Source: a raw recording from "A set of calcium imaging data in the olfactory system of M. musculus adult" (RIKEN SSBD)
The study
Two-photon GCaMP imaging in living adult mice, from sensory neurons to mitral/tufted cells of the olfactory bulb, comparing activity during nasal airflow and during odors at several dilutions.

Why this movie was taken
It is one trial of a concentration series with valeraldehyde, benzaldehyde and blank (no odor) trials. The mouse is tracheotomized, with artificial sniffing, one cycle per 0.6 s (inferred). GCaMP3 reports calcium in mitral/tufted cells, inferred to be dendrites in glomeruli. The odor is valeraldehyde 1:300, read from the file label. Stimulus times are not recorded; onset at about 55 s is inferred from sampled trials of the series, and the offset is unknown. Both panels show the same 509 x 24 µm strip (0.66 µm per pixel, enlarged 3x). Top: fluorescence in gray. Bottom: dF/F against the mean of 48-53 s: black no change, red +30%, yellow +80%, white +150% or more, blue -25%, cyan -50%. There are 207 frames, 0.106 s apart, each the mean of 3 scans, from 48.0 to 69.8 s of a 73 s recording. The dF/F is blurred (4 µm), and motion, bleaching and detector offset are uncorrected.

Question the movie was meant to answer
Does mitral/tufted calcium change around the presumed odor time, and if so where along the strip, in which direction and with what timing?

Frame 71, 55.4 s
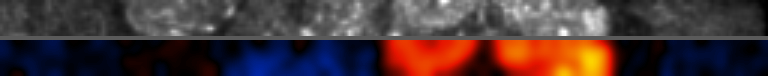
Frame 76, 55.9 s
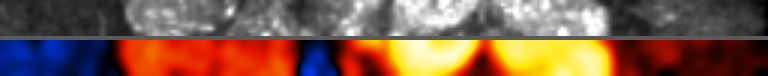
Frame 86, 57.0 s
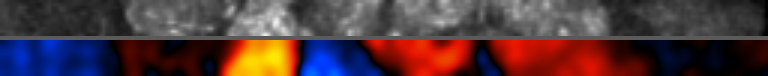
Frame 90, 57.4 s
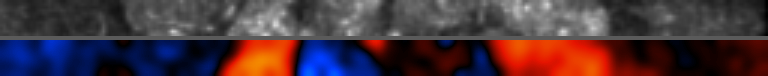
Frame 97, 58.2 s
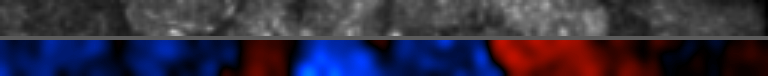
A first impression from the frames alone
Odor leaves a near mirror-image afterstate: excited glomeruli end suppressed and suppressed ones end raised. Seen: at 59.5 s the broad glomerulus is strongly raised while the brightest glomerulus and far-end domain are below baseline. From about 62 s the far-end domain and then the brightest glomerulus rise above baseline, while the first-excited and broad glomeruli stay below it to 69.8 s. Earlier notes report that a blank trial lacks this lasting decline. Inference: sensory adaptation could silence the excited set, and release from lateral inhibition or receptor block could lift the others. The afterstate would then briefly hold a negative image of the odor. The rule is imperfect: the small domain and rounded glomerulus end near or above baseline despite being excited.

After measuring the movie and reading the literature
Strong odors leave an inverted after-pattern in glomeruli
In one mouse, all 13 strong glomerular responses at odor onset were followed by a level below the starting one after the odor, while 10 of 15 weak or negative responses were followed by a raised level; published work already describes such an inverted odor afterimage.

Not testable here: cause, because no sensory input or inhibition was imaged; repeatability of one condition, because each has one trial; and odor timing, because no stimulus trace exists. The pattern is seen; its mechanism is not.

After valeraldehyde 1:300 the first-excited and broad glomeruli settle about 0.2 below their pre-odor level, while the far-end domain and the brightest glomerulus settle 0.31 and 0.17 above it. Over four odor trials and seven regions in one mouse, 13 of 13 strong onset responses end below baseline, 9 of them beyond the blank's range, and none high; 10 of the other 15 end high. Only four regions were truly inhibited at onset and three of those are the same domain, so the raised half mostly describes weak responders. The effect is clear in three odor trials and weak at valeraldehyde 1:8100.

The first reader's rule needs one correction: the afterstate follows the first two or three sniffs (pooled rho -0.88) and is unrelated to the map late in the odor (rho 0.06). Some glomeruli are already low by 58-60 s, before the apparent odor end. The relation survives removal of any region or trial and holds within glomeruli (p=0.005). Against it stand the rounded glomerulus, raised after benzaldehyde 1:100, a weak negative ranking in the blank (rho -0.61, p=0.15), and a benzaldehyde response that predicts the valeraldehyde afterstate equally well.

Sniff rhythm fell below half in 6 of 11 strong cases, all in three glomeruli, and in 1 of 13 others. It does not follow onset strength within glomeruli (p=0.39). It suggests lost airflow drive there, not a general rule.

The processing is unlikely to have made this. I used the gray panel, not the color map; three-scan averaging leaves the 0.6 s cycle resolved; clipping is under 0.05%; registration changes nothing; neighbours move oppositely; the effect fills 14-16 of 16 subpatches in five regions. The detector offset is not subtracted, so magnitudes are not absolute. The 48-69.8 s excerpt means that recovery is not seen. A small local focus change is not fully excluded, since fine structure changes more in odor trials than in the blank.

PMC13066794, the nearest paper opened, already reports anticorrelated post-odor patterns in mouse mitral/tufted glomerular calcium and favours release from local inhibition. PMC8059884 and PMC4585128 favour reduced input. What is left as possibly new is the onset window as predictor and the rhythm loss in some glomeruli; the probable source paper could not be opened. Repeated trials with axon or glutamate imaging beside mitral/tufted calcium would decide.

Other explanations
1. Lasting local or lateral inhibition of excited glomeruli by bulb interneurons: could lower calcium and reduce rhythm; it must last over 8 s and spare adjacent glomeruli; untested. 0.25 as main cause of the low half.
2. Residual odor after offset: could hold some glomeruli inhibited and excite others. For: H rises from about 65 s to +0.45 at the end of Bz 1:300, with rhythm up 3.8-fold. Against: abrupt changes at 61-62 s. 0.35 as a contributor to the high half.
3. Valve or flow change: the blank raises D by +0.19 during 56-61 s, so the valve is not neutral, but D is -0.02 afterwards. 0.05 for the afterstate.
4. Motion, focus, bleaching: neighbours move in opposite directions, registration changes nothing, strip mean +1.6%, blank stable. Against this dismissal: within-ROI fine structure falls more in odor trials (down to 0.72 for E at Bz 1:100) than in the blank (0.98-0.99); I read that as activity change, but a small local focus shift is not excluded. 0.04.
5. Indicator undershoot after large transients: could dim excited glomeruli, not raise others. 0.06 as main cause of the low half.
6. Fixed glomerular ranking or spontaneous drift: the within-glomerulus test (p=0.005) and blank argue against; but the Bz 1:300 response predicts the Val 1:300 afterstate as well as its own does, and the blank ranks weakly negative. 0.1.

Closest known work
Nearest: PMC13066794 (opened; 2026). Same cell class and signal: two-photon GCaMP of mitral/tufted dendrites in mouse glomeruli, 5 s odors. ON and OFF vectors anticorrelated, ON responders suppressed after odor, ON-suppressed glomeruli activated, persistent inverted afterimage. Differs: hundreds of glomeruli and many trials at fixed concentration (it leaves concentration scaling open); no sniff-locked rhythm in the passages retrieved. Left as possibly new: onset window as predictor, and rhythm loss in some glomeruli.
PMC3761593 (Patterson et al. 2013, odor afterimage in bulb): not in the open collection; known by title and citation only.
PMC8059884 (opened): M/T suppression nearly always accompanied by reduced glutamate; more adaptation at higher concentration; no inverted after-map in the passages read.
PMC4585128 (opened): habituation after 30 s odor is peripheral; tests later responses, not post-odor level.
PMC3578271 (opened): juxtaglomerular OFF and inhibited cells, some with rebound (4 of 7); other cell class.
PMC7198493 (opened): depolarization silencing of sensory neurons, including by mechanical stimulation, mainly in OMP-deficient cells; mechanism lead only.
PMC7335155 (opened): antagonism in sensory neurons, mixtures; not aftereffects.

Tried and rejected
Late odor response (58-61 s) as predictor: pooled rho 0.06. 56-61 s mean: pooled rho -0.54, but Bz 1:100 +0.18, Val 1:8100 -0.43 (p=0.34), within-glomerulus r -0.04. Exact sign inversion: rejected; by onset and |x|>0.06, 9 excited end low, 4 excited end high, 3 inhibited end high, 0 inhibited end low. Sharp counterexample: B at Bz 1:100, +0.53 at 56-61 s then +0.15. Only 68% of excited columns end low in the main movie, and 40% at Bz 1:100, by the 56-61 s response. Rhythm loss as a general rule of strong onset: rejected (6 of 11; within-glomerulus p=0.39). Odor specificity: not shown (a check matrix). Onset windows tried: three in a check, seven in a check, all reported; the onset window was chosen after seeing the traces.

